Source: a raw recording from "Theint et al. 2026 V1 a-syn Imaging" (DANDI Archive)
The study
Lewy body dementias involve alpha-synuclein aggregates in cortical neurons and impaired visual perception. Thy1-jRGECO1a mice were injected in primary visual cortex (V1) with alpha-synuclein pre-formed fibrils, which seed aggregates, or a control solution, then imaged awake through a cranial window over the following months.

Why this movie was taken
It is one of many recordings of spontaneous and visually evoked activity, not chosen for what it shows. Awake, head-fixed mouse 408, upper layers of V1, 3 months after injection; the file does not say which injection. Two-photon imaging of jRGECO1a, a red calcium indicator that brightens in neurons and their processes when they fire; it does not report aggregates. Left: fluorescence, fixed contrast. Right: same field, dF/F against each pixel's 30th percentile, black 0% to white +79%; faint flickering grain is photon noise. By protocol, gratings drifting in one of 8 directions were shown to the opposite eye for 1 s, with 3 s of gray between; onsets and directions are not in the file. Excerpt, 0 to 59.6 s, 150 frames, 0.4 s each (4 raw frames averaged at 10 Hz), so fast transients are blurred. Rigidly aligned in plane; motion in depth remains; bleaching uncorrected. Pixels 1.1 µm; orientation may be rotated or mirrored.

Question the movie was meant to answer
Which neurons and processes change fluorescence during grating viewing, when, and is any activity shared or repeated?

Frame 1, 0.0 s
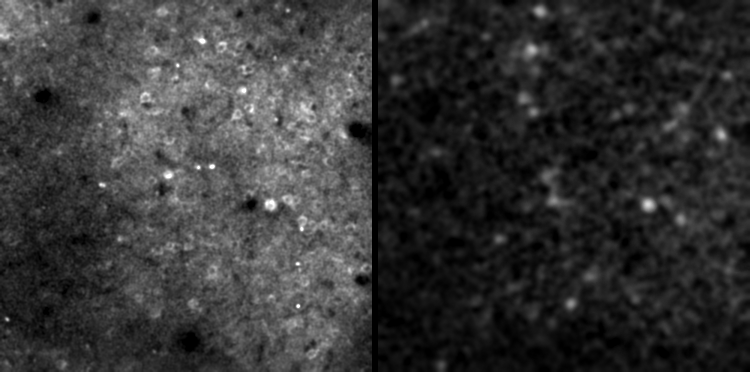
Excitatory neurons in the upper layers of V1 carry the signal here, since Thy1 drives jRGECO1a mainly in pyramidal cells. Many somata appear as rings because the indicator fills the cytoplasm and is largely excluded from the nucleus; the haze between them is neuropil, the tangle of dendrites and axons. Round dark gaps are probably blood vessels, which lack indicator. Some compact bright spots could be indicator accumulated in lysosomes, known for jRGECO1a, or autofluorescent lipofuscin; neither brightness nor shape identifies synuclein aggregates.

When a neuron spikes, calcium enters through voltage-gated channels and jRGECO1a brightens within tens of milliseconds, then decays over several hundred. In mouse V1, many such cells prefer particular grating directions, so changing directions should recruit different subsets, on top of activity linked to arousal and running. The experiment asks whether fibril seeding alters that recruitment, though this animal's injection is unknown.

At this moment activity is sparse. One bright soma beside a vessel is clearly above its own baseline, a few other ringed cells are modestly raised, and a thin oblique streak suggests a weakly active dendrite or axon. Most somata and neuropil sit near baseline, so there is no population-wide event. One frame cannot separate a visual response from spontaneous firing.

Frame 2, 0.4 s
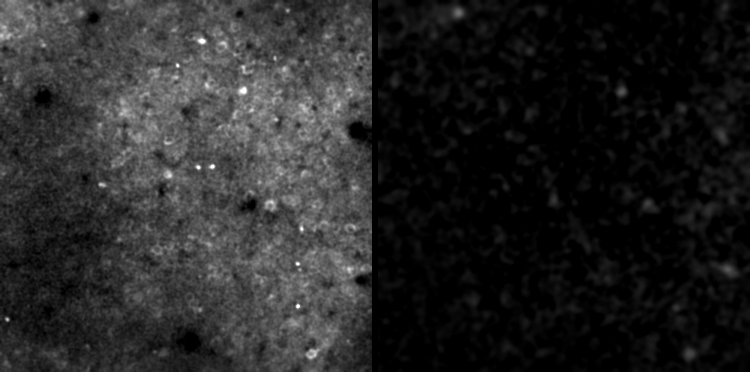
Population activity drops together: neuropil loses about 8% of its brightness within 0.4 s, and the soma beside the vessel falls from its strong peak to only slightly above baseline. The other raised somata and the thin oblique process fade with it. Calcium removal by pumps and exchangers, plus release from the indicator, is fast enough for this, since jRGECO1a fluorescence in Thy1 lines halves within about 110 to 180 ms (PMC6181368).

Compact bright spots and the outlines of quiet cells keep their contrast across this step, so neither refocusing nor a change in illumination explains the dimming. Some rings look fainter and others clearer, including one well away from that vessel, but each cell's own calcium sets its ring's contrast and photon noise adds to it. The shared fall therefore probably means less spiking and less synaptic activity in the many axons and dendrites that make up neuropil. Whether a visual response or an arousal-linked fluctuation is ending cannot be told. No newly recruited ensemble is evident.

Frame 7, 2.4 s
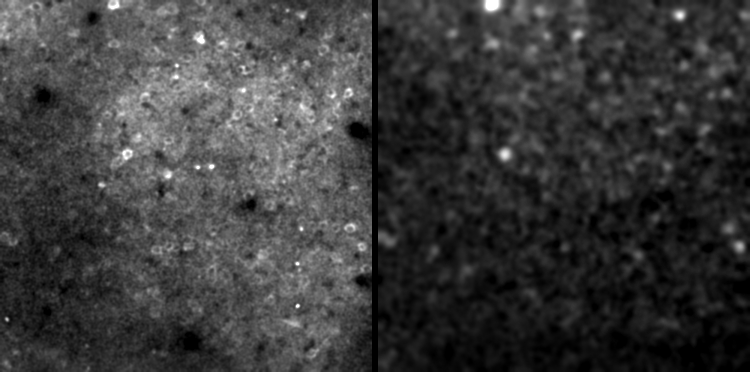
One pyramidal neuron fires alone, and then a wider set of cells lights up. The soma beside the central vessel brightens sharply at 0.8 s while its neighbours and the neuropil change far less, and falls most of the way back within 0.4 s, so it probably fired a short burst. It was also bright at 0.0 s, so this is probably its second burst in a second.

By 1.6 s the field is quiet. At 2.4 s several scattered somata brighten strongly, and neuropil is about 15% brighter than at 1.6 s, mostly on one side of the field. Neuropil pools many axons and dendrites, so this could be shared input from a grating or arousal. The vessel-side neuron does not take part: it has sunk to its resting brightness, its ring still faintly visible against brighter neuropil. Quiet cells keep their outlines, so the newly bright cells are probably recruited rather than brought into focus. The rise has yet to show a decay or a repeat.

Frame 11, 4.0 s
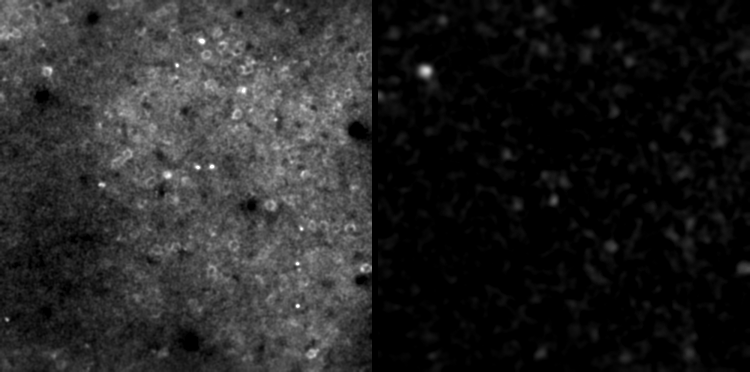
Pyramidal neurons fire in a staggered sequence rather than as one ensemble. The scattered cells active at 2.4 s now show decays: one soma falls within 0.4 s while its ring stays visible, which supports a real calcium transient, and another at the field's edge stays strong through 2.8 s and fades by 3.6 s. Other somata peak at 2.8 s, one builds to a maximum at 3.2 s, and a largely different group brightens at 3.6 s, including the central vessel-side neuron, probably firing again. Its ring is still visible at 4.0 s, but its signal is back near baseline.

The broad neuropil rise eases by 2.8 s, so any strong shared drive was brief. Such turnover could reflect different visual responses or spontaneous firing; without onsets, I cannot tell.

At 4.0 s one neuron stays bright from 3.6 s while nearly everything else drops, and neuropil dims by about 7%. Quiet cells keep their outlines, so this looks like a real lull in which that one neuron probably keeps spiking.

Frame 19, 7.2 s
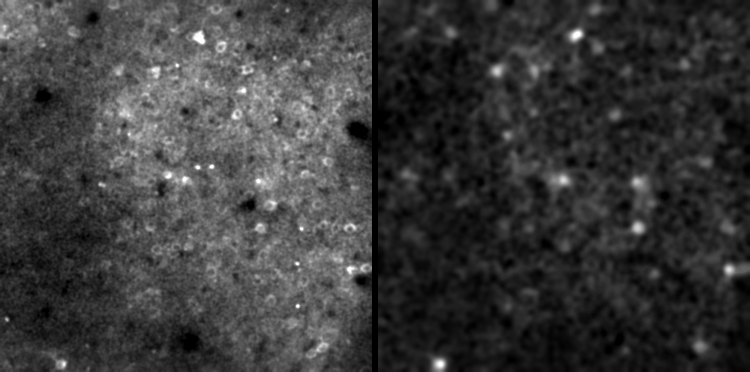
Pyramidal neurons first fire a few at a time, then many brighten together. The neuron still bright at 4.0 s is dark by 4.4 s, when a different soma lights up almost alone for a single frame. From 5.2 to 6.0 s one cell a short distance from the central vessel stays raised, probably through repeated spiking, since one short burst should largely decay within that time. It falls at 6.4 s, when neuropil reaches its lowest level so far, about 9% below usual, and at 6.8 s almost every cell is still near baseline.

At 7.2 s about ten scattered somata, some near the central vessel, rise with much of the neuropil. This resembles 2.4 s and suggests shared input, from a grating or arousal. The gap is about 4.8 s, not a clear match to the 4 s stimulus cycle. The neuron beside the central vessel joins only weakly, so recruitment is selective. Cells outside the active set keep their outlines, which favours real recruitment over a change of focus. Its decay has yet to be seen.

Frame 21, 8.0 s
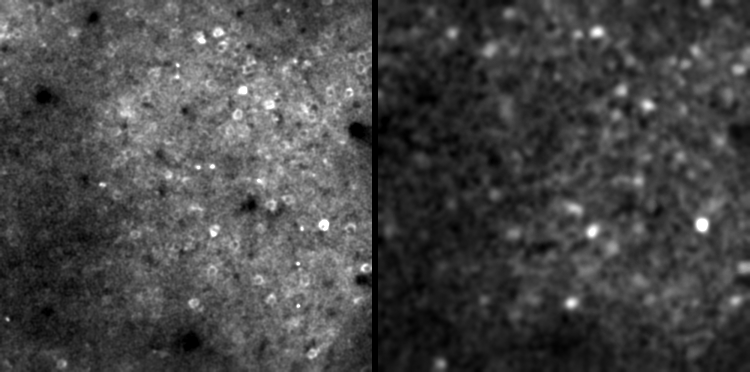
Pyramidal neurons hand activity to a largely different set, and at 8.0 s produce the broadest rise so far. Most cells raised at 7.2 s have dimmed by 7.6 s. The soma at the field's far edge falls stepwise while its ring stays visible, so it probably fired and then cleared its calcium. Another ringed cell peaks at 7.6 s and fades by 8.0 s, still in view.

At 8.0 s two somata on opposite sides of the central vessel brighten strongly from near baseline, one the strongest signal in the field and probably a burst. Many others join, several of them strongly, while the vessel-side neuron is only weakly raised.

Neuropil eases at 7.6 s and then climbs to about 15% above its usual level, more on one side. Quiet cells keep their outlines and contrast through the dip and rebound, so renewed shared input is the likelier cause than movement in depth. A grating response is possible, but a rise in arousal would look similar.

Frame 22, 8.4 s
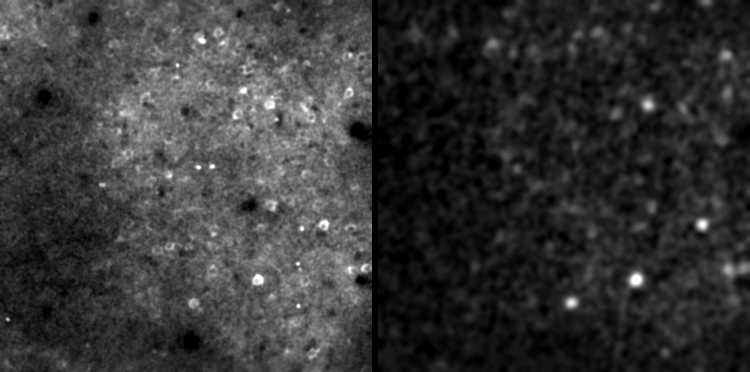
Firing narrows to a few pyramidal neurons as the wider rise at 8.0 s collapses. One soma that was only modestly raised at 8.0 s, with its ring already faintly visible, becomes the strongest signal in the field. Its neighbours do not brighten with it, so it probably fired a burst. A faint thin streak runs away from near this cell and could be one of its dendrites or a passing axon, but the link is not resolved.

The strongest neuron at 8.0 s is dimmer but still clearly raised, with its ring in view, as expected if calcium is clearing after a burst, perhaps with some further spikes. Several other somata stay raised, so their activity outlasts part of the neuropil's.

The other strongly active soma at 8.0 s, across the central vessel, falls to about a third of its peak and is still above its resting brightness, so it too is probably clearing calcium after a burst. It rests at little more than background, which is why its outline fades. Neuropil loses roughly half of its rise, so the shared drive is weakening rather than gone.

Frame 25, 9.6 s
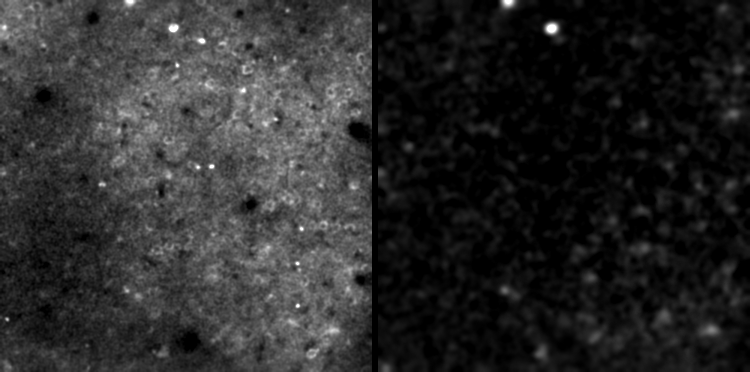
Firing moves from the 8.4 s cells to one pyramidal neuron beside the central vessel, then to two neurons near the field's edge. By 8.8 s the strongest 8.4 s neuron has fallen to a small residue with its ring still visible, which supports a brief burst followed by calcium clearance. The other bright cells drop too, while neuropil changes less.

The vessel-side neuron rises moderately at 8.8 s, stays raised at 9.2 s and is back near baseline by 9.6 s. This is another, weaker bout of firing.

One edge neuron becomes very bright at 9.2 s and the other climbs in steps from 8.8 to 9.6 s. Both are at their strongest at 9.6 s as neuropil falls back to its usual level, so they do not simply follow it. Sustained firing explains this best: a single burst should decay within a few hundred milliseconds, and neighbouring outlines do not change as they would if these cells had moved into focus. They may share input or a grating preference, though one overlap cannot show that.

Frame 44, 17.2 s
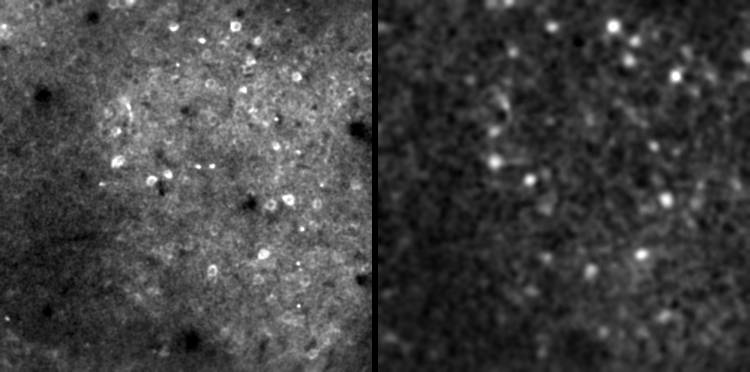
Pyramidal neurons go from near silence to widespread activity, building over several seconds with changing membership. Both edge neurons are still bright at 10.0 s and fade together by 10.8 s, when neuropil is about 10% below its usual level. Quiet cells keep their outlines, so this is a real lull. The vessel-side neuron is among the first to fire after it, at 11.6 s. One edge neuron climbs again from 12.8 s to a peak at 13.6 s, which is repeat firing.

From 14.8 s scattered somata brighten. The vessel-side neuron is strong at 16.0 and 16.4 s and much lower at 17.2 s with its ring visible, while its immediate neighbour lights up, so distinct cells take turns. Another soma far from that vessel is very bright at 16.0 s and fades over the next second. At 17.2 s a group elsewhere joins, a curved process, probably a dendrite, brightens, and neuropil reaches about 13% above usual.

Grating input or arousal could drive this build-up. A slight shift of the focal plane around 16 s cannot be excluded, but it would not produce such staggered rises and falls.

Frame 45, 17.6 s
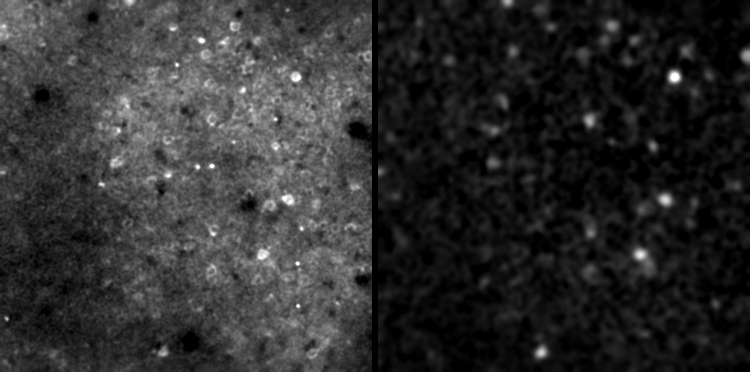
The widespread activity of 17.2 s collapses within 0.4 s, but three pyramidal neurons keep their calcium high. All three were already bright: one is at least as strong as before, and the other two, one of them near a vessel, dim only modestly. Neuropil drops by about 9% around them, so their signal is not just local background. Continued spiking is the likeliest explanation, because Thy1-expressed jRGECO1a halves within about 110 to 180 ms once firing stops (PMC6181368).

The strongest neuron at 17.2 s falls to less than half with its ring still visible, which supports a real transient now clearing. The curved process also fades. Only a few somata newly brighten, including one near the field's edge and a ringed cell that was already rising.

Another soma bright at 17.2 s, beside a small vessel, falls to about a third but remains above its resting level, so it too fired and is clearing calcium. Cells therefore leave the shared event at different rates, and its end is a real fall in population activity, although nothing here shows whether a grating ended.

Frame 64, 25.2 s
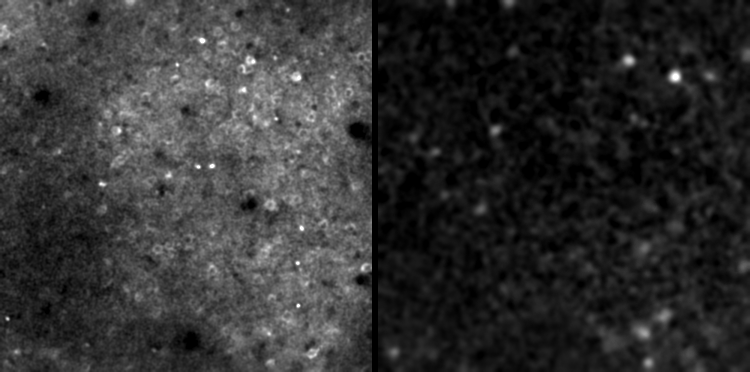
Pyramidal neurons drop back to near silence, then two of them become active together twice. By 18.8 s the three persistent neurons and the neuropil are at or below baseline, with neuropil about 10% down while quiet cells keep their outlines, so this is a real population lull. At 20.0 s one soma fires almost alone and stays raised at 20.4 s.

At 21.2 to 21.6 s the strongest neuron of 17.6 s lights up again with a nearby soma and an edge cell, while neuropil rises and branching processes appear. The pair is low at 22.8 and 24.0 s, when a different group around and beyond the central vessel is active, including the vessel-side neuron. At 25.2 s the pair is bright again and that group has faded, the vessel-side ring still visible.

The pair was also active at 17.2 s, so it has now fired three times at intervals of about 4 s, as the grating cycle would predict. A returning focal plane would not explain this, since other cells look the same in the quiet frames between. Shared visual input is the likelier cause, though three repeats do not prove it.

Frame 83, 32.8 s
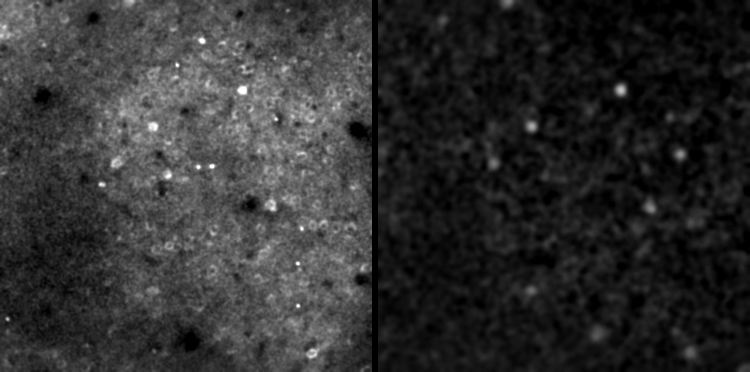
Pyramidal neurons change membership every second or so, then briefly share a field-wide rise. By 26.4 s the pair is back at baseline and three somata elsewhere are bright. At 26.8 to 27.2 s another soma far from the central vessel becomes by far the strongest in the field. One neuron close to the vessel brightens at 27.6 s, an adjacent soma joins by 28.0 s and peaks at 28.4 s, and the vessel-side neuron climbs to become the strongest at 28.8 s as neuropil rises about 10% above usual. Grating input or arousal could drive this.

At 30.4 s the vessel-side neuron is low with its ring still visible, which supports a real burst that cleared, while a different soma fires strongly. Neuropil then sinks, lowest at 32.0 s, with quiet cells' outlines unchanged, so this is a real lull. The vessel-side neuron fires into it almost alone from 32.0 s, peaks at 32.4 s and is easing at 32.8 s as other somata join.

That repeat, nearly 4 s apart, fits the stimulus cycle. The pair does not return, which a change of grating direction could explain.

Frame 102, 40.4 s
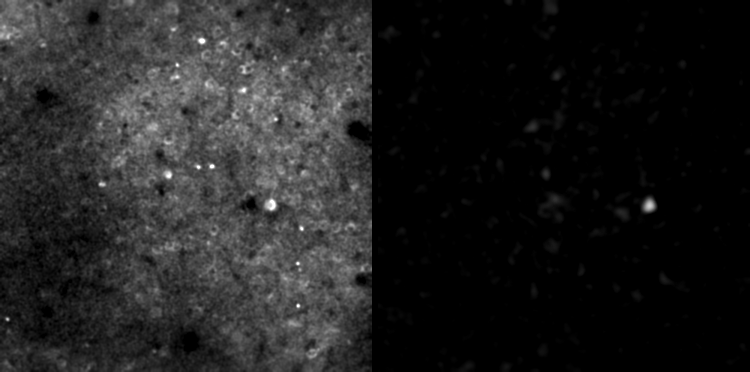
Pyramidal neurons keep taking turns, and the vessel-side neuron fires three separate bursts, the last almost alone. Most cells and neuropil drop below baseline at 34.0 s, a real lull about 8% deep. At 35.2 s scattered somata and neuropil rise together, and one of the brightest is a soma already active at 32.8 s, now stronger. Another 32.8 s soma returns at 36.8 s without it, so cells that overlap once need not repeat together. By 38.0 s a largely different group near one edge is active over low neuropil.

The vessel-side neuron bursts at 36.0 s, is silent by 38.0 s, and at 38.8 s gives one of its strongest responses together with its immediate neighbour. It declines through 39.2 and 39.6 s, is at rest by 40.0 s, and fires again at 40.4 s while neuropil is about 7% below usual. Each rise is from rest, so these are separate bouts of spiking rather than local background. The 36.0 and 40.4 s bursts continue a spacing near 4 s, as grating drive would give, but the extra burst at 38.8 s shows that the cell also fires at other times.

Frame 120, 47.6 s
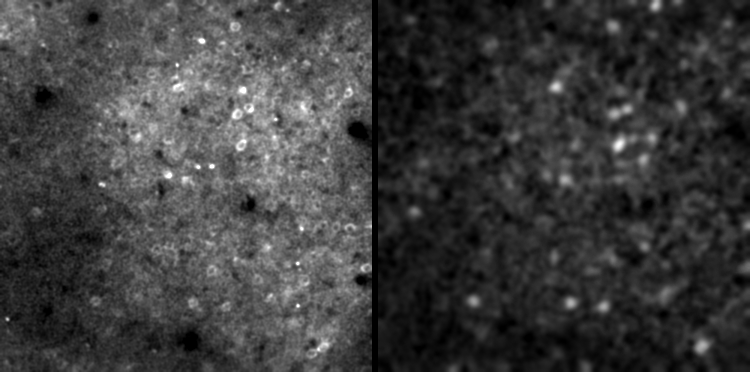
Pyramidal neurons go from one cell's burst to near silence, then brighten in two different groups. The vessel-side neuron falls to a weak residue by 41.6 s with its ring still visible, so the burst at 40.4 s was probably real. It is barely raised at 44.8 and 45.2 s, about when another 4 s repeat would fall, so its drive is weak on this cycle.

At 42.8 s scattered somata light up, including one below the central vessel and a pair near the field's edge. The first of these and one of the pair brighten again at 46.4 s with new, stronger neighbours, after falling to rest in between. The vessel-side neuron is at its resting brightness both times. Shared input could explain this partial repeat, perhaps from gratings.

Activity drops at 46.8 s. At 47.6 s that group is gone, while ringed somata across the central vessel and the neuropil rise broadly, neuropil to about 10% above usual. The vessel-side ring is hard to see against that brighter neuropil but has not dimmed below rest, so this is a switch between groups of active cells.

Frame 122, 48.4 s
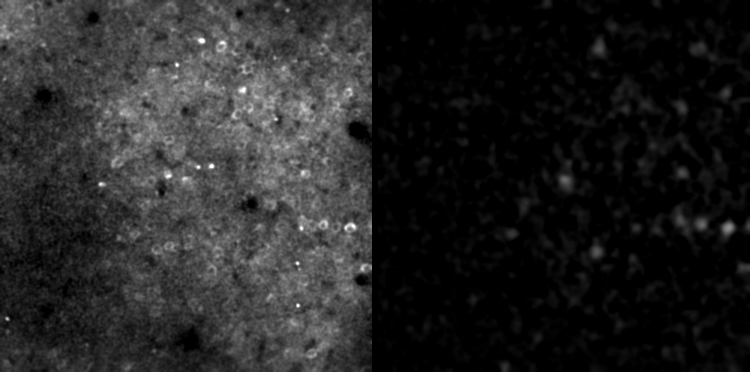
Firing narrows from the broad rise to a small cluster of pyramidal neurons near the field's edge. Neuropil dims at 48.0 s and is slightly below its usual level by 48.4 s. Two adjacent somata raised at 47.6 s fade one after the other, and their rings remain faintly visible, which supports real transients clearing at different rates.

As the others fade, one edge neuron jumps to become the strongest in the field at 48.0 s. Its ring was already visible near baseline, so it probably fired a burst; at 48.4 s it is weaker but still raised, while the nearby soma brightens from a faint ring. Their staggered activity could come from shared local input or a common grating preference, though they may simply overlap by chance.

The strongest soma of 47.6 s falls by about half at 48.0 s and nearly to rest by 48.4 s, and another far below the central vessel holds its signal for 0.4 s longer before dropping. These stepwise, cell-by-cell declines are what calcium clearance after spiking would give. The quieting is therefore real, though it does not show that a grating ended.

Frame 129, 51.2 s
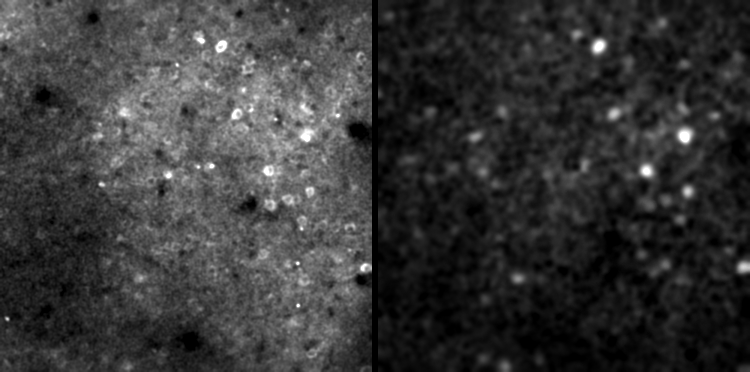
Pyramidal neurons fall nearly silent, then many brighten together. The edge cluster is near baseline by 48.8 s, and its strongest neuron's ring is still faintly visible, which supports a real burst that cleared. At 49.2 s a few scattered somata light up, among them an edge neuron already seen at 9.6, 29.2 and 41.2 s. Those bouts are separated by near multiples of 4 s, as grating drive would give. A soma close to the central vessel stays strong at 49.6 s as neuropil falls, dwindles to a trace at 50.4 s, rises again at 50.8 s and is low by 51.2 s. Its ring remains visible, so it probably fired two separate bouts. Neuropil is about 11% below usual at 50.4 s while quiet cells keep their outlines, so this is a real lull.

Another soma far from that vessel builds from near baseline through 50.8 s to a strong peak at 51.2 s, when several others and the neuropil join. Grating input or arousal could drive this, about 3.6 s after the previous broad rise. Two of the brightest somata had little visible ring beforehand because they rest near background brightness.

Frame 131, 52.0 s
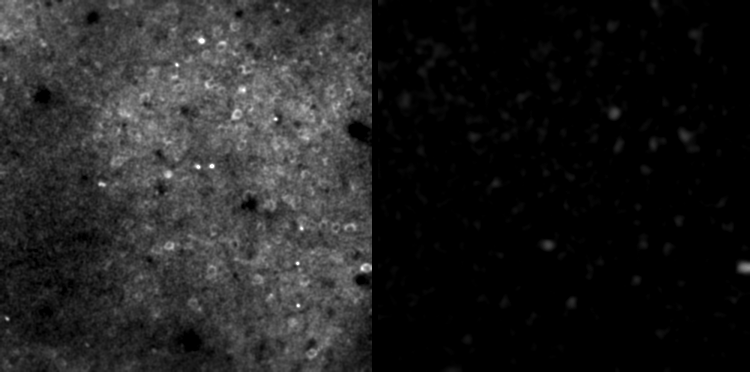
Pyramidal neurons drop out of the wide rise within 0.8 s, while one beside a vessel at the field's edge outlasts them. That neuron strengthens at 51.6 s as most others and the neuropil fade, then dims but stays clearly raised at 52.0 s with its ring in view. Later or longer spiking followed by calcium clearance would explain this better than local background.

One of the brightest somata of 51.2 s, far from the central vessel, keeps its ring at 51.6 s while its signal falls to a small residue, which supports a real burst. Another ringed cell brightens modestly at 51.6 s and is near baseline at 52.0 s, still visible, so it probably fired briefly.

Two other bright somata fall in steps, with a residue at 51.6 s that is almost gone by 52.0 s, as expected when calcium clears after spiking. Neuropil swings from about 7% above to 6% below its usual level over the same 0.8 s while quiet cells keep their outlines. The collapse is therefore a real, shared fall in activity, although it does not by itself mark the end of a grating.

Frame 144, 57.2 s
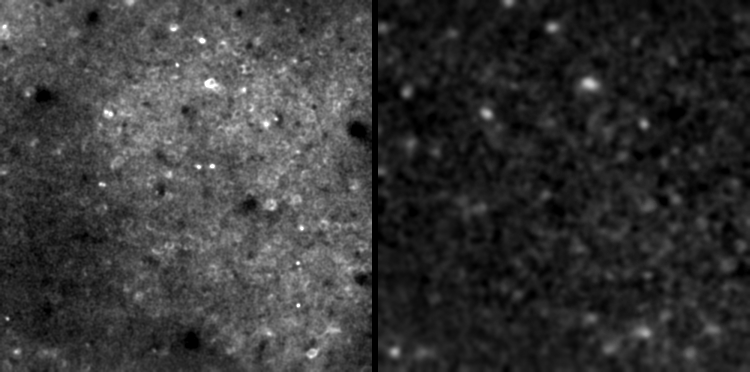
The vessel-side pyramidal neuron fires its strongest visible burst of this interval, then activity moves to other cells. It is already rising at 52.4 s, and at 52.8 s its soma reaches the +79% display limit and a thin process leading away brightens with it. This is probably a proximal dendrite, where back-propagating spikes open calcium channels. The soma is still raised at 53.2 s and only slightly so by 53.6 s with its ring in view, so calcium cleared within 0.8 s. Another ringed soma, faintly raised at 52.0 s, brightens alongside it and then fades.

At 54.4 s an edge neuron becomes strongest. It drops at 54.8 s and climbs again to 55.6 s, which indicates renewed spiking. In between, at 55.2 s, several scattered somata and the neuropil rise together. Almost everything falls by 56.4 s, and a largely different group brightens at 57.2 s, with neuropil about 7% above usual. Gratings or arousal could drive these rises, but only 2 s separates the last two, so at most one is likely to be the onset of a grating. The vessel-side neuron is only weakly raised at 57.2 s.

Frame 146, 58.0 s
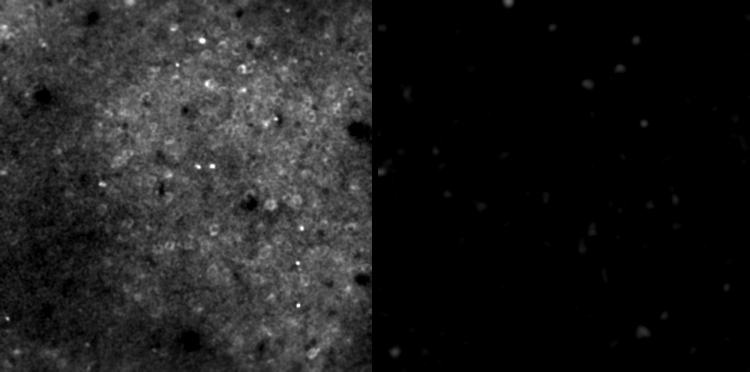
Pyramidal neurons hand activity on once more before the whole field dims. By 57.6 s the strongest soma of 57.2 s has dropped to about half and another bright soma is back near baseline. A cell that was only modestly raised becomes one of the strongest in the field, probably through a short burst. Near one edge, a soma stays raised while its close neighbour brightens, another partial overlap rather than a fixed ensemble.

At 58.0 s neuropil and nearly all somata fall below baseline, neuropil to about 10% under its usual level. A few cells keep weak signals, including that burst cell, now at about a quarter of its 57.6 s signal, the edge pair and a soma at the opposite edge, now the strongest. Residual calcium after spiking explains these staged declines. The vessel-side ring stays visible without a response, and quiet cells keep their outlines, so the dimming is a real fall in spiking and synaptic activity across the field. A drop in arousal is one possible cause, but it cannot be separated from the end of a grating response.

